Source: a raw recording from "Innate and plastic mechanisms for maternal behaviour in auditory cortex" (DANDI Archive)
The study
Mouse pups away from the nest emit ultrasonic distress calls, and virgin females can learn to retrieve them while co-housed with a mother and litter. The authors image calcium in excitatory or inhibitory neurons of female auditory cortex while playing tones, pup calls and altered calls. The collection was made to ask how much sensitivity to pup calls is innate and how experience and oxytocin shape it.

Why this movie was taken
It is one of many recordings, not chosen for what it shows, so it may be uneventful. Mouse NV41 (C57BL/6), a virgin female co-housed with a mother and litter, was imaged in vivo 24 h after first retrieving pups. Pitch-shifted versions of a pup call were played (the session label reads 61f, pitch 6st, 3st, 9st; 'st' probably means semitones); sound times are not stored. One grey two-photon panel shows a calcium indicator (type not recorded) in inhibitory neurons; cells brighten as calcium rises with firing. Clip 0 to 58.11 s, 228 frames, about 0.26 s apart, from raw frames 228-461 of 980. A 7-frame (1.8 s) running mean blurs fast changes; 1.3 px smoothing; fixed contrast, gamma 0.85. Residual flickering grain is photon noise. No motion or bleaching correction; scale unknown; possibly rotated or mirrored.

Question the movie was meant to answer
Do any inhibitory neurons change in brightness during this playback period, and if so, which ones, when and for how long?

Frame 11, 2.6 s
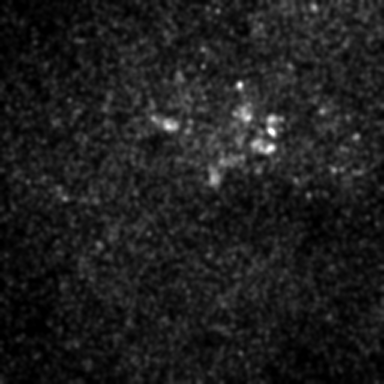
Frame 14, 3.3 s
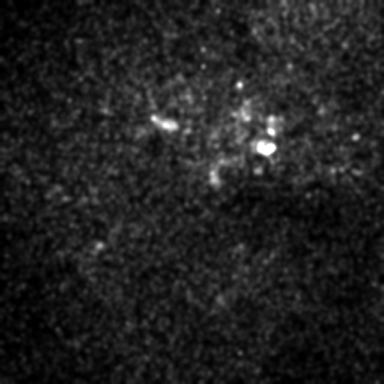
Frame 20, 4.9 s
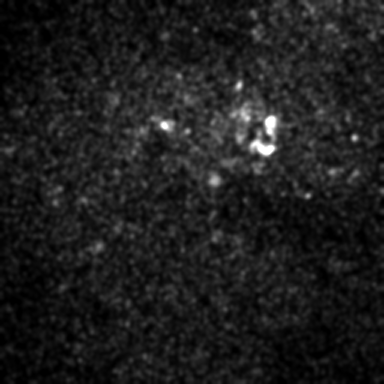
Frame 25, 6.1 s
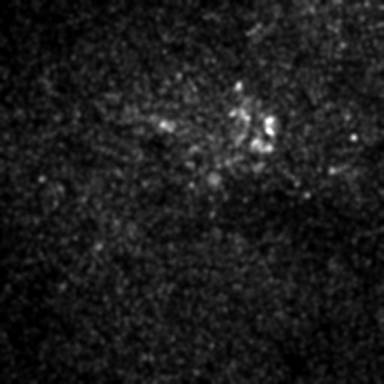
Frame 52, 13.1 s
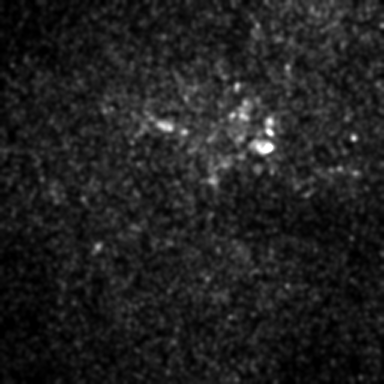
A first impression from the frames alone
Response sizes may repeat every third event, as three cycled pitch shifts would produce. Seen: peak tissue rises of about 14, 15 and 5%, then 14, 8 and 5%. The third and sixth are the weakest, and the lower structure is also weakest in those two. From the background, three shifts (6, 3 and 9 st) were played, possibly as single calls in rotation. Inference: one version may recruit inhibition least, which would be a readable tuning signal without a stimulus log. Evidence is thin: if order were random, the two weakest of six would fall three apart in 3 of 15 arrangements, the pattern was noticed afterwards, and the second and fifth differ nearly twofold.

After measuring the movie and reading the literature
Brain response sizes differ; three-beat cycle unproven
In one minute from one mouse, inhibitory tissue in the hearing cortex brightened six times about ten seconds apart, and by peak size the third and sixth were weakest, but six events are too few to show that three sounds were playing in rotation.

The decisive test, folding about 24 events against a stimulus log, cannot be run: the clip holds six events and no log. The test that can be run does not support the rotation (p = 0.20).

If a mouse hears three versions of a pup call in rotation, and her inhibitory neurons prefer two, response sizes should go strong, strong, weak and repeat. The first reader saw that in six events from one mouse.

The events are real. The whole field brightens about every 10.2 s (p 0.002 or less). The change scales with local baseline and spares a bright dot, which argues against stray light. A similar spacing appears in three other pup-call movies by one surrogate test, but in only one of three by a stricter test, and the tone movies are not cleanly free of it. That sounds cause the events is therefore inference.

Sizes also differ. Neuropil peaks of 25, 27, 6.5, 22, 14 and 9.5% stand against quiet fluctuation of 1.9%. Simulated identical events, passed through the same averaging and frame sampling, differ by at most 24%, so processing did not create the fourfold range. Events three and six are the two weakest in 6 of 15 regions, including the whole field and the bright blob at the cluster's lower edge, but not in 9 of 15. About half the blob's pixels hit the display ceiling in its four large events, which evens them out.

The rotation is unproven. Pairing by three ranks third of fifteen in neuropil and blob. Events two and five, which should match, differ by 6 to 16 points. The sixth event is a 3.3 s swell instead of a brief flash; with wide or recentred windows event five replaces it among the neuropil's weakest. A decline through the minute explains 40% of neuropil variance and 79% in the upper cell. Lateral movement does not predict size; depth and arousal were not measured. A four-call rotation fits worse. The test is also weak: a true cycle with realistic variability would rank first in only 23-36% of simulations, so rotation is not refuted either.

The record gives no order, and the paper could not be opened. Unequal responses to altered calls are known in rat auditory cortex (PMC4073926); what is left is unlabelled size variation in inhibitory neuropil of one mouse.

Verdict: unequal responses confirmed in six events; three-step rotation undecided, about 18% likely. Pitch preference is untested.

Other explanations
1. Three calls in fixed rotation, one weakly effective (first reader). For: peak order strong-strong-weak twice; label names 6, 3, 9 st; 24.7 intervals fit 8 x 3. Against: p = 0.20; 2 and 5 differ about twofold; event 6 is broad and window-dependent; 9 of 15 regions disagree. Likelihood 0.18.
2. Four-call rotation with unshifted 61f. For: label names 61f; 6 x 4 also fits 24 trials. Against: needs 1=5 and 2=6, observed 25.0/14.1 and 26.9/9.5%, p = 0.76 neuropil, 0.53 blob. Likelihood 0.05.
3. Adaptation or waning responsiveness. For: linear trend explains 40% in neuropil and 79% in the upper cell, more than period three there (37%). Against: only 21% in the blob; cannot explain 3 below 4. Partial contributor, 0.4.
4. Movement, focus or brain state. For: pre-event structure correlation is lowest before event 3, 0.879 against 0.895-0.911. Against: correlation of size with lateral motion 0.00. Depth and state not measured. Focus 0.1; state cannot be excluded.
5. Stray light or gain change. Against: block-wise change scales with baseline and the dot at (231,109) does not follow. Below 0.05.
6. Processing. The 7-frame mean and frame sampling of six identical simulated events give peak differences of at most 6% for 0.8 s events and 24% for 0.3 s events, too small for the fourfold range. Clipping does flatten the blob's strong events. Choosing a 6-event excerpt from ~24 could by chance yield the pattern: not excluded, and the main weakness.

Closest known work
Nearest opened: PMC4073926 (passages opened): rat A1 units respond selectively to individual ultrasonic calls and more strongly to original than temporally transformed ones. Same: altered calls can drive auditory cortex unequally. Differs: rat, spikes, time-warping instead of pitch, known stimulus labels. Left as new here: only unequal, unlabelled responses of inhibitory neuropil during pitch-shifted playback in one mouse; pitch preference is not shown.
PMC6751373 (passages opened): mouse auditory cortex spiking and network variability change with movement, pseudorandom tone clouds. Same: a non-stimulus source of response variation. Differs: electrophysiology.
PMC8387235 (passages opened): related co-housing study, auditory cortex photometry and pup-call playback, pseudorandom tones for mapping. Differs: no pitch-shifted inhibitory imaging in passages read.
PMC5830453 (passages opened): tagged auditory cortex neurons, wriggling calls and USVs; targeted recordings.
PMC13321355 (passages opened): brain-wide pup-call responses; cites the source paper for excitatory-inhibitory rebalancing.
PMC5128782 (not opened; abstract opening only): maternal plasticity for vocalizations in core auditory cortex.

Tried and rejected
Period two explains 7-8% of variance in neuropil and blob. Four-cycle p = 0.76 and 0.53. Corner blocks rank 6th to 9th of 15 for period three. The left process is the one region where period three ranks 1st of 15, but its trend is also strong (R2 0.72 and 0.62), and one best among 15 regions is expected by chance. First ROIs were misplaced by the 26 px label strip; redone in a check. A sham calculation in a check failed (no window qualified); replaced in a check. Ridge inversion of the running mean gives neuropil peaks 43, 50, 16, 43, 30, 17%, but integrated area makes event 6 (37.7) equal to event 4 (38.6). My earlier statement that tone movies show no clear 10 s peak is narrowed, since one of two surrogate tests finds a component there.

